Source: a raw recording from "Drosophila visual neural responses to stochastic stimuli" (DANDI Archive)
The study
The authors image neurons of the motion-detection circuit in the optic lobe of living fruit flies during visual stimulation, and alter ion channel expression in single cell types to ask how the timing of excitatory and inhibitory inputs relates to the speed tuning of motion detection. Tm3 neurons are excitatory medulla inputs to the direction-selective T4 cells.

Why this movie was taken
It is one of many recordings in the collection, from a female control fly (label Tm3_ArcLD, no manipulation listed); others have RNAi against ion channels in Tm3. It was not chosen for what it shows and may be uneventful. The single panel is two-photon fluorescence (930 nm excitation) of the voltage indicator ArcLight in Tm3, which dims slightly on depolarisation; changes may be too small to see. What was shown to the fly during the clip is not stored. Horizontal stripes or uniform flicker are probably stray stimulus light. The clip covers 0 to 59.69 s, cut from a longer session, with 4 raw frames averaged per frame (about 0.31 s; rate taken as 13 Hz, though a header says 3 Hz). Frames appear already motion-corrected, and 83 strongly shifted raw frames were moved back, so black margins and jumps can be artefacts. Lightly smoothed, fixed contrast, no bleaching correction; scale not recorded, orientation uncertain.

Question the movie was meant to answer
How does the membrane voltage of unmanipulated Tm3 neurons behave over time during visual stimulation?

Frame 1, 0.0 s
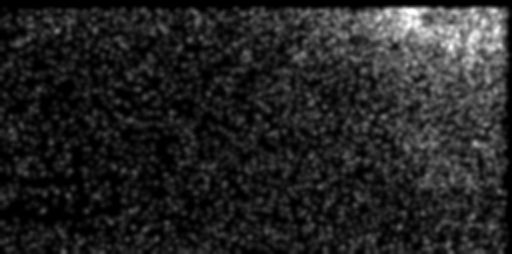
Tm3 neurons carry the brightness-increment (ON) signal from the fly's outer medulla toward its motion detectors. In other work, photoreceptors drive the lamina cell L1, whose glutamate inhibits its targets. Light hyperpolarises L1, and the resulting drop in glutamate depolarises Tm3. Each Tm3 arborises in the outer medulla, sends a process through to the deep layers, where it excites T4 dendrites in layer M10, and continues to the lobula. T4 compares this fast excitation with differently timed excitatory and inhibitory inputs, so Tm3's membrane kinetics should help set the speeds T4 prefers. The recording samples that voltage in an unmanipulated fly, as a baseline for channel knockdowns.

ArcLight sits in the Tm3 membrane and dims when the cell depolarises, so absolute brightness mostly reflects how much labelled membrane is packed into a place. Here it is concentrated in one uneven, patchy band at a corner of the imaged tissue, probably a layer of densely packed Tm3 arbors or terminals, with fainter, diffuse signal beside it and little elsewhere. Single neurites or columns cannot be resolved, and the layer cannot be named. One frame gives no resting potential or response: this is only the reference for later changes.

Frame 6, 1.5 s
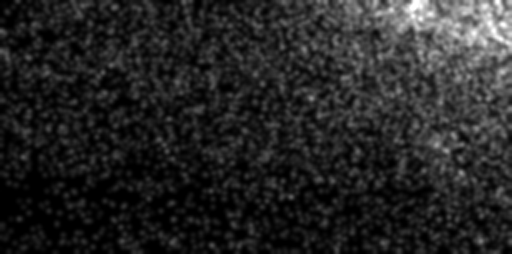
The Tm3 neurons show no voltage response that stands out over this second and a half. The same densely labelled band persists with its brightest patch, and its ArcLight signal neither dims nor brightens steadily; the frame-to-frame speckle is about what photon noise would give. The band slides slightly relative to the field as the margins close, so brightness changes along its edge reflect tissue position or alignment rather than membrane potential.

This does not mean that the cells are silent. In other work, medulla neurons such as Tm3 signal with graded potentials that change ArcLight fluorescence by only a few percent. Brief ON depolarisations, followed by recovery, would be blunted by 0.3 s averaging, and columns seeing different contrasts could cancel across the band.

A faint patch lies apart from the band, clearest now but weakly suggested earlier. It could be a second level of Tm3 arbors, though it is too dim to be sure.

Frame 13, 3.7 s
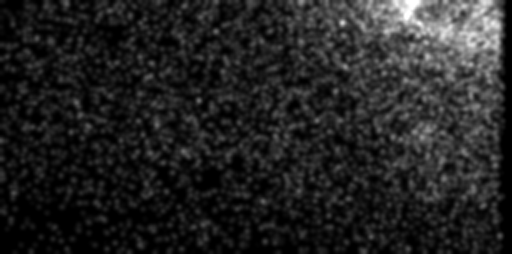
The Tm3 population still shows no depolarisation or hyperpolarisation that can be separated from tissue movement and photon noise. The brightest part of the labelled band looks stronger and more wedge-shaped now, but it took a similar form around 2.2 s and softened in between. ArcLight would brighten if these cells hyperpolarised, yet when this membrane is followed as the tissue shifts it is no brighter now than its average so far. The wedge therefore reflects where the tissue lies in the field and chance differences in photon counts, not a response. The brain is probably shifting with the fly's own movements, and alignment corrects sideways shifts but not shifts in depth.

The faint patch apart from the band reappears at about 2.5 s and again now, displaced in roughly the same direction as the band. That supports its being real labelled tissue, perhaps a second level of Tm3 arbors, rather than chance noise. Its fading in between is within the noise and should not be read as a voltage signal.

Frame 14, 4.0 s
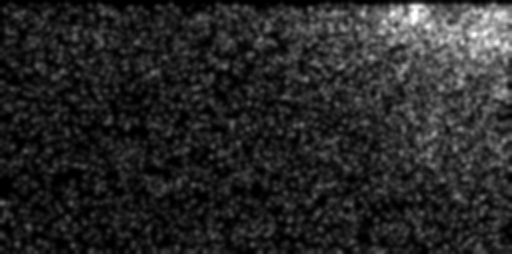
The Tm3 arbors have moved relative to the imaging field, and this movement together with photon noise, rather than a shared voltage response, best explains the change. The brightest part of the band loses its wedge shape and looks dimmer within one 0.3 s step, while labelled membrane farther along the band stays bright and looks more distinct. The margins jump at the same moment, so the alignment changed too.

Dimming is the direction ArcLight would report for depolarisation, and the indicator, which responds within tens of milliseconds (PMC3842285), is fast enough for Tm3 to produce it in this time. But when the tissue is followed through the shift, this membrane loses only about 9%, close to the scatter it shows from frame to frame, and its neighbour loses nothing. A small depolarisation could be hidden beneath that noise.

The faint separate patch looks melted into the diffuse signal, but it is still somewhat brighter than the tissue around it, so its fading is no evidence of a local response. A second level of Tm3 arbors remains unconfirmed.

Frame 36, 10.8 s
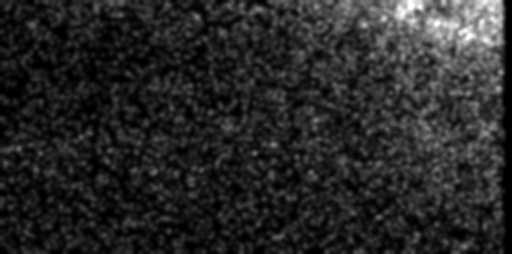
The Tm3 population holds no lasting depolarisation or hyperpolarisation over these seven seconds that the recording can detect. Its labelled band keeps two dense concentrations of membrane, and their ArcLight signal varies without a steady trend. The patch that looked dimmer at 4.0 s is bright again by about 6.2 s, softer at 7.4 s, when the tissue is displaced most, and bright once more now. Most of these swings are no larger than the photon noise of a single frame, so they need neither a voltage change nor a change of focus. The narrower, crisper look of the band now may be chance as well.

The lack of a trend also argues against strong bleaching so far. Faster ON responses could be missed, since in other work Tm3 responds transiently.

The faint signal apart from the band reappears in roughly the same place at 5.2, 8.6 and 9.5 s, so labelled tissue is likely, though a second arbor level remains a guess.

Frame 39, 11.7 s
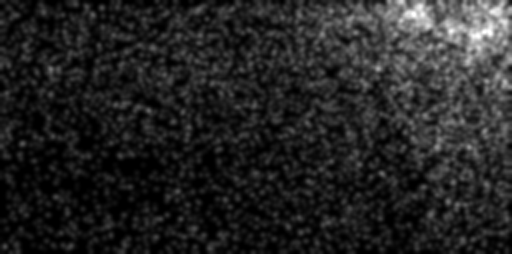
The Tm3 arbors shift within the imaging field again, with no voltage change that can be separated from this movement. Their two dense concentrations of membrane sit closer to the field edge at 11.1 s, blur into a broader band at 11.4 s, and by 11.7 s lie farther into the field as distinct patches. A shared depolarisation should dim labelled membrane without displacing it. When the membrane is followed through the shift, its brightness dips in one frame only and is back at 11.7 s, so changing position and photon noise explain this better.

The area with little labelled tissue, far from the band, is darker after 10.8 s. With few Tm3 membranes there, this is unlikely to be ArcLight reporting voltage; less stray stimulus light is a possible cause. If so, the fly's visual input may have changed too, but no matching Tm3 response stands out.

The faint separate patch is compact at 11.1 and 11.4 s in nearly the same place, then merges into the diffuse signal. This strengthens the case for real labelled tissue, though not specifically for a second arbor level.

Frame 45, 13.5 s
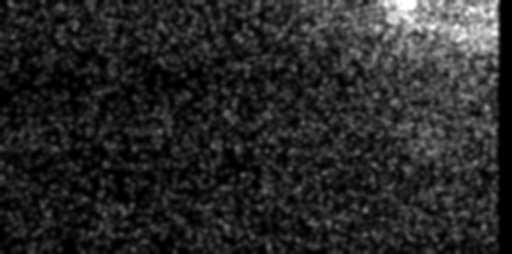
The Tm3 neurons still give no voltage signal that stands out from noise, even though one dense concentration of their membrane ends the interval markedly brighter. ArcLight would brighten if these cells hyperpolarised, for example after light fell in their part of the visual field. This concentration blurs at 12.0 s, sharpens at 12.3 to 12.6 s, softens at 13.2 s and is compact and intense at 13.5 s, about 20% above its average so far, while its neighbour along the band does not brighten to match. A rise that size in one frame is only two to three times the scatter that photon noise alone produces here, and one such value is no surprise among many frames. A brief hyperpolarisation of those columns cannot be excluded, but one frame cannot show it.

The faint separate patch is visible at 12.3 and 12.6 s and again, diffusely, at 13.5 s, keeping roughly the same distance from the band as both shift. That is how labelled tissue fixed in the same neuropil should behave. Whether it is a second level of Tm3 arbors remains a guess.

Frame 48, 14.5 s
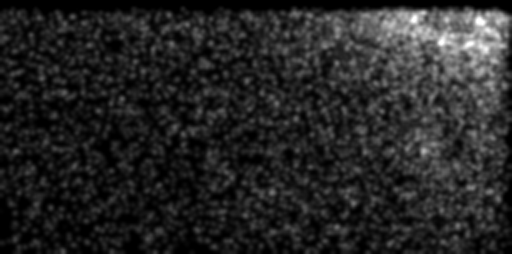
The Tm3 arbors move within the imaging field again, and the brightening at 13.5 s does not last, so it was not a sustained hyperpolarisation. By 13.8 s that concentration of membrane has spread into a blurred, broader glow. Its peak partly returns at 14.2 s, and by 14.5 s the band has broken into several small, crisp points. Voltage would scale the ArcLight signal of the same membrane rather than redraw its outline, and chance photon counts could produce such points, so they should not be read as individual Tm3 processes from one frame. The cropped margin is wider at 14.5 s, but the tissue has moved with it, so about the same membrane is still in view.

The faint separate patch fades at 13.8 s, then returns at 14.2 and 14.5 s in nearly its 13.5 s position despite the jump in alignment, again favouring fixed labelled tissue. The intense speck within it at 14.2 s is gone one frame later, so it is not evidence of a cell responding.

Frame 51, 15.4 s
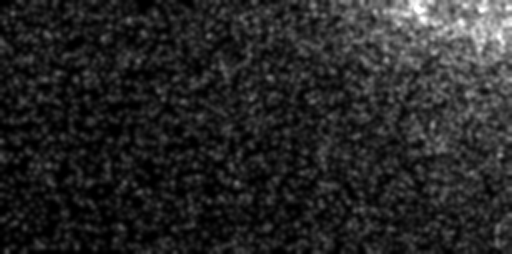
The Tm3 band keeps both of its dense concentrations of membrane through this second, with no lasting shared dimming or brightening that would report a voltage change. The small, crisp points of 14.5 s merge into a broader glow at 14.8 s, so brief noise explains them better than individual Tm3 processes. Two patches re-form by 15.1 s, when the band as a whole is about 9% brighter than its average, the direction expected of hyperpolarisation. It is back to its usual level at 15.4 s, and a single frame this bright is only about twice the usual scatter. The margins close over the same steps and the band now runs into the field edge, so some labelled membrane probably lies beyond the imaged area and total brightness is a poor guide to potential.

The sparsely labelled area keeps its usual level, so there is no sign here of a change in stray stimulus light. The faint separate patch is lost at 14.8 s, diffuse at 15.1 s and weakly back near its earlier place at 15.4 s, consistent with fixed tissue close to the detection limit.

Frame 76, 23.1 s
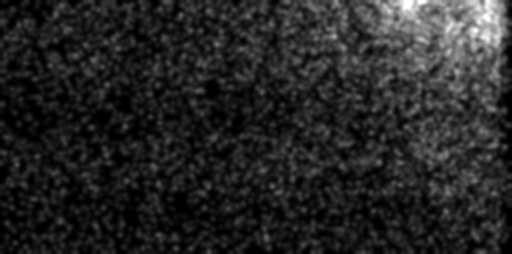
The Tm3 population shows no sustained, shared departure from its baseline voltage over these eight seconds. Both dense concentrations of labelled membrane persist. The one nearer the corner holds its level, but the other is on average about 9% dimmer than in the first ten seconds. A depolarisation or bleaching shared by the population should dim both, so a slow change in which membrane lies in the optical plane is likelier, though a local change in those columns cannot be ruled out. The band looks softest at 20.6 s, when it also lies against the field edge, and its bright patches are back by 21.8 and 23.1 s, so cropping and noise explain that dip.

A flat average is what a transient cell might give: in other work, Tm3 responds most to change, and its voltage decays back quickly. It would look the same if these columns received little effective stimulation, so the frames cannot tell the two apart.

The faint separate patch recurs, clearest at 19.1 to 21.8 s, at a roughly constant distance from the band, further supporting fixed labelled tissue. The sparsely labelled area brightens and darkens again, so the darkening at 11.1 s was not lasting and is weak evidence for a stimulus change.

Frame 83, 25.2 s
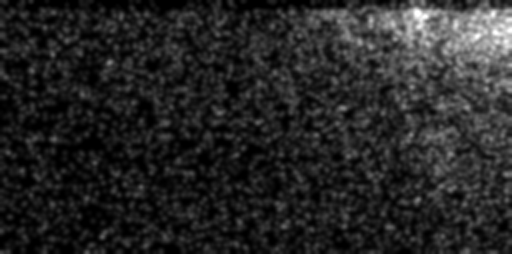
The Tm3 neurons again hold no voltage change that can be told apart from movement and noise. At 23.4 s one dense concentration of their membrane fades while its neighbour looks streaked, but both are back by 23.7 s and present at 25.2 s. Tm3 cells are retinotopic, each serving a small part of the visual field, so depolarisation in one group of columns without the other is possible in principle. Here, though, the fading is only about 10% for one frame, little more than the usual scatter, and it coincides with a jump in alignment, so it is no evidence of a response. The softer, thinner band at 24.6 to 24.9 s lies against the field edge, so part of it is cut off; the membrane still in view is not dimmer.

The streak lasts one frame, too briefly to call it a Tm3 process. The faint separate patch is clearest at 23.1 to 23.7 s and again at 25.2 s, still consistent with fixed labelled tissue.

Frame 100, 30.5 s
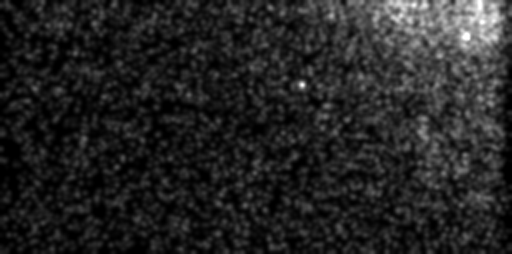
The Tm3 population is still near its baseline halfway through the clip, with no shared depolarisation or hyperpolarisation that the recording can resolve. Both dense concentrations of labelled membrane survive. The band is streaked at 26.2 s, softer at 27.1 s, crisp at 27.7 s and shifted sideways at 30.5 s, where the edge of the imaged area comes into view. When the membrane is followed through the shifts, its brightness varies no more than photon noise predicts, so these changes in outline carry no voltage signal.

Intense specks appear at 27.1, 28.6, 29.5 and 30.5 s, each somewhere different and some far from labelled tissue. They are unlikely to be Tm3 activity: depolarisation dims ArcLight, and in other work these cells signal with graded potentials across whole arbors. Brief detector noise is likelier, including for the speck within the band at 30.5 s, and this probably explains the one I noted at 14.2 s.

The faint separate patch recurs, most clearly at 26.2 and 29.5 s, as fixed labelled tissue should.

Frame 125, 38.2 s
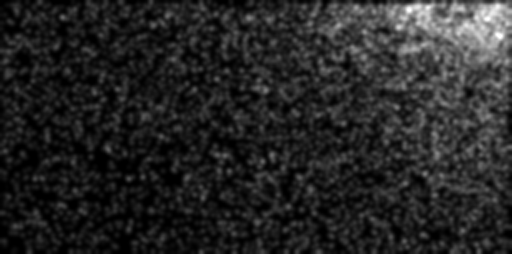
The Tm3 neurons stay close to their baseline voltage for another eight seconds, with one doubtful exception. The dense concentration of membrane nearer the corner is about 7% brighter for two to three seconds from 35.1 s, the direction ArcLight reports for hyperpolarisation, and is back near its usual level by 37.8 s. The rise is hardly beyond chance once several regions and durations are considered, the alignment shifts during it, and the other concentration shows no clear matching change, so it is not good evidence of a response. That other concentration is softer at 34.5 and 36.9 s but bright at 35.7 and 38.2 s, swings that fit photon noise and cropping. A stable baseline is what one would expect if the cells' resting conductances, probably mostly potassium, hold them steady between brief inputs, but the recording does not test this.

The isolated speck at 30.5 s is gone by 31.7 s, as noise should be. Bright points appear within the dense membrane at 31.7, 32.9 and 38.2 s, but each lies in a different place once the tissue's shift is allowed for, so they are not one densely labelled varicosity.

The faint separate patch returns at 31.7, 32.9, 35.7 and 36.9 s at a similar distance from the band, then is barely distinguishable at 38.2 s. It still looks like fixed labelled tissue.

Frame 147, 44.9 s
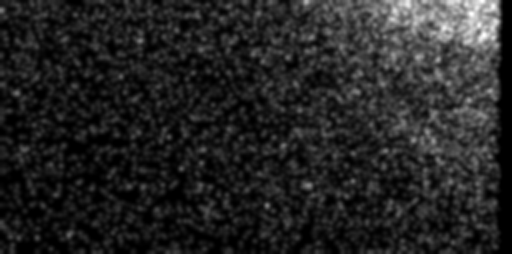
The Tm3 neurons again stay near baseline, with no lasting shared voltage change over these seven seconds. Both dense concentrations of their membrane persist. The band is softer at 39.4 s, carries crisp points at 40.3 s and is broad and bright again by 41.5 s. ArcLight reporting voltage should not redraw the membrane's outline this way, so shifting position and noise remain likelier. At 43.4 s the band dims by about 10%, the direction of depolarisation, and most strongly near the corner, but it recovers by 43.7 s. The raw images averaged at 43.4 s were aligned differently, so smearing explains this dip better than a shared response. At 44.9 s the band still runs into the edge of the imaged area, so its extent there says nothing about potential.

The faint separate patch is clearest at 41.5 and 42.8 s, and by 44.9 s it has shifted with the band, as tissue fixed in the same neuropil should.

At 43.7 s much of the sparsely labelled area is darker on one side of a roughly horizontal boundary. Stray stimulus light changing partway through the scan could explain that, but no distinct Tm3 response accompanies it. A brief ON or OFF response could still be lost in the noise.

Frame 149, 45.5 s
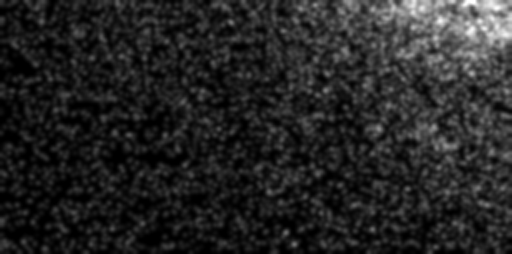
The Tm3 arbors show no voltage change over this half second that can be told apart from movement. Both dense concentrations of their membrane persist as the cropped edge retreats: it is only partly filled at 45.2 s, so the raw frames averaged there were aligned differently, and it is gone by 45.5 s. The band then looks more broken, with fainter signal reaching farther below it. ArcLight responding to a shared depolarisation would dim the same membrane, but when that membrane is followed through the sideways shift its brightness at 45.5 s is the same as at 44.9 s. Because the shift falls within the averaging time, it would also blur any brief ON response in these cells.

The faint separate patch is diffuse at 44.9 s, hardly distinguishable at 45.2 s and more compact at 45.5 s. Such a fast loss and return lies within the noise, and still fits fixed, weakly labelled tissue better than a local Tm3 response.

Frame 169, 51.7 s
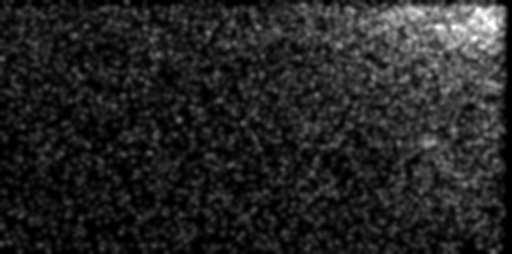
The Tm3 neurons show no shared depolarisation or hyperpolarisation over these six seconds that the recording can resolve. The two dense concentrations of their membrane are, however, no longer alike: the one nearer the corner keeps its level, while the other is now about 14% dimmer than in the first ten seconds. A shared depolarisation or uniform bleaching should dim both, so a slowly changing plane through the arbors is likelier, and a local voltage change cannot be proved or excluded. The dimmer one drops further at 48.0 to 48.3 s and recovers by 48.6 s, a dip within the noise. The one nearer the corner looks compact at 47.7 s, more broken at 49.5 s and compact again at 51.7 s, but its brightness hardly differs, so only noise and position separate those frames. If unmanipulated Tm3 cells are answering the stimulus with small, brief graded responses, finding them would probably require averaging over many stimulus repeats.

The faint separate patch is diffuse at 46.5 and 48.6 s, more compact at 49.5 s, weak at 50.8 s and most distinct at 51.7 s. ArcLight would brighten there if that membrane hyperpolarised, but noise explains its losses and returns. Its small size now would also suit a varicosity or a Tm3 process crossing the plane, so a second arbor level is only one possibility.

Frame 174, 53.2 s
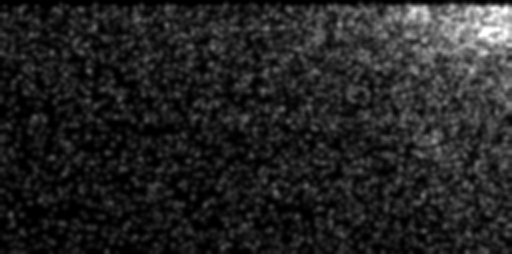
The Tm3 neurons still show no shared voltage change. Both dense concentrations of their membrane persist, but the one nearer the corner is broader and more broken from 52.0 to 52.9 s, then compact and intense at 53.2 s, about 14% brighter than one frame before. ArcLight would brighten if those columns hyperpolarised. Yet the rise is little more than twice the scatter that photon noise produces there, and the neighbouring concentration softens in the same step by no more than its own scatter. Opposite voltage changes in two groups of retinotopic columns are possible, but one averaged frame cannot show them.

The faint separate patch goes from compact at 51.7 s to diffuse, then looks drawn out obliquely at 52.6 and 52.9 s, before becoming diffuse again. Its outline in any one frame is mostly noise, but when the frames so far are averaged on the shifting tissue, the patch is elongated with the same slant in each successive stretch of about five seconds. That suits a Tm3 process crossing the plane at an angle better than a round varicosity, although an obliquely cut strip of a second arbor level is possible too. Its distance from the band stays about the same, as expected of fixed tissue.

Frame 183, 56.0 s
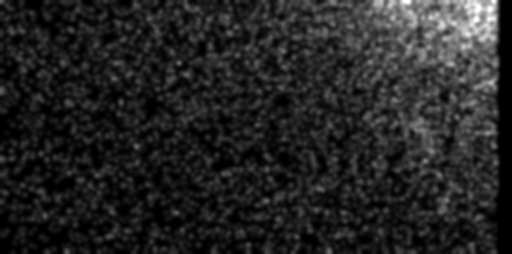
The Tm3 neurons show no shared voltage change, and the intense signal at 53.2 s was not a sustained hyperpolarisation: that concentration of membrane is back to its usual level one step later. The sparsely labelled area also darkens in places at 53.5 s, possibly from less stray stimulus light, without a matching Tm3 response. Both dense concentrations look bright at 54.2 s, broader at 54.8 s and are still present at 56.0 s, when the whole band has shifted sideways with the cropped margin. When the membrane is followed through these steps, its brightness varies only as photon noise would make it.

The faint separate patch is most compact at 55.4 s and, by 56.0 s, has shifted with the band, as tissue fixed in the same neuropil should. At 56.0 s it is drawn out along the slant that its averaged image has kept. The apparent arm in another direction at 53.5 s is too faint for a single frame to establish. A constant orientation is what a Tm3 process or a strip of arbor fixed in the tissue should show.

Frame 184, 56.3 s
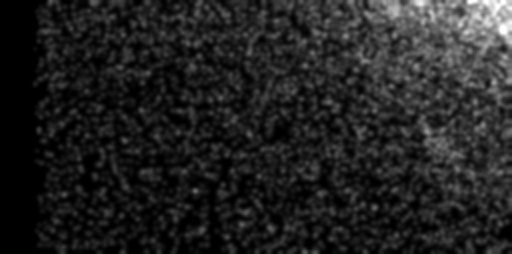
The Tm3 neurons show no voltage change that can be separated from a sideways shift of the labelled tissue. Both dense concentrations of their membrane persist as the cropped edge moves from beside the band to the opposite side of the field. The faint separate patch is displaced in the same direction by a similar amount, as expected if both lie in the same neuropil. A shared depolarisation would dim ArcLight without moving its source.

An intense point appears at the margin of the band. It is much brighter than a graded hyperpolarisation should make ArcLight, and allowing for the shift, its site was already within the imaged area at 56.0 s without such a point. Detector noise is likeliest, though a varicosity entering focus is possible.

The separate patch is more compact and keeps roughly its 56.0 s slant. That agreement adds to the case for an elongated labelled structure, but a single Tm3 process remains a guess.

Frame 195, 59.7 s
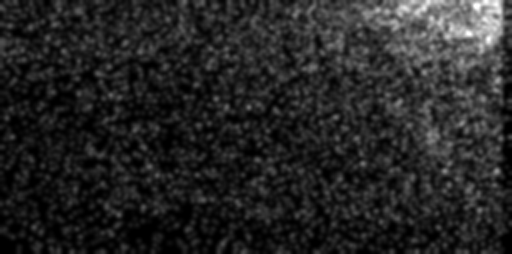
The Tm3 neurons end the minute with no shared voltage change that this recording can resolve, but the two dense concentrations of their membrane have drifted apart in brightness. In the last several seconds one averages about 17% below its level in the first ten seconds, while the one nearer the corner is about 4% above it. A shared depolarisation or bleaching alone should dim both, and the labelled tissue has also crept slowly toward the field edge, so a changing plane through the arbors is the likeliest cause. Some bleaching, or a slow local voltage change, could be mixed in. At 59.7 s the two merge into a broader band, but neither is brighter when followed on the tissue, so no hyperpolarisation is indicated; a partly filled margin in the same frame shows that alignment changed.

The intense point of 56.3 s is gone by 56.9 s, favouring noise over a varicosity. The faint separate patch slants the same way at 57.8 and 59.1 s as at 56.3 s, strengthening the case for an elongated labelled structure, though its identity remains a guess.

Quiet frames do not mean quiet cells: in other work, Tm3 responses are graded and transient, so testing for them here would need the stimulus timing and averaging over repeats.

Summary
Tm3 neurons carry ON signals toward the motion detectors. In other work, light hyperpolarises L1, its inhibitory glutamate release falls, and Tm3 depolarises and excites T4 (PMC6845231, PMC5435463). Tm3's membrane kinetics should therefore help set T4's speed tuning. ArcLight in the Tm3 membrane dims on depolarisation, but its absolute brightness mainly reflects how much labelled membrane lies in the optical plane.

From 0 to 59.7 s, this control population held no shared voltage change that the recording could resolve. One dense band, probably packed arbors or terminals, usually showed two concentrations of membrane (11.7, 25.2 s) that sometimes merged (59.7 s). When this membrane is followed as the tissue shifts, its frame-to-frame variation is no larger than photon noise predicts, so the single-frame brightenings (13.5, 53.2 s) are not evidence of responses. A one-frame dip at 43.4 s falls on differently aligned raw images. There was a slow change: the concentration nearer the corner stayed level or rose by about 5%, while the other lost about 20% over the minute. A faint separate patch was present throughout.

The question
The movie answers this only partly, and weakly. The unmanipulated Tm3 population shows no shared step or slow wave of voltage, within limits: a dimming of the whole band by about 10% for one second, or 8% for three, would usually have stood out, but graded responses of a few percent, known from other work, would not. The slow trends differ between the two concentrations, which fits a drifting plane through the arbors better than a shared depolarisation or uniform bleaching, though some bleaching or local voltage drift could be mixed in. The movie does not show how Tm3 responds to stimuli. Brief responses would be blunted by 0.3 s averaging, and columns seeing different contrasts could cancel. Without the stimulus record, no change can be assigned to light. The record shows neither that the cells were silent nor that they responded transiently.

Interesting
1. The faint patch is brighter than its flanks in every frame once the tissue's shift is allowed for, and it is elongated with a constant oblique slant. I am confident that it is labelled tissue. Other control flies in this collection show separate labelled layers with thin processes in the gap, so a Tm3 process or part of a second arbor level are both plausible. A z-stack and sparse labelling would tell.

2. The band's two concentrations drift apart in brightness. I am confident of the trend but not of its cause: tilt or depth drift is likeliest, with local bleaching or a local voltage change as alternatives. One other control fly dims by about 14% over its minute and another hardly changes, so such drift is not the same in every control. A second, voltage-insensitive membrane marker would separate focus from voltage.

3. The neuropil shifts in episodes (11.1 to 11.7, 44.9 to 45.5 s). If the fly's own movements cause this, its behavioural state may change too, and in other work activity and octopamine alter the responses of downstream motion-sensitive neurons, probably partly through changes upstream of them (PMC4443275). Whether Tm3 is affected here is speculative. Filming the fly and comparing stimulus-locked Tm3 responses in still and active periods would test it.

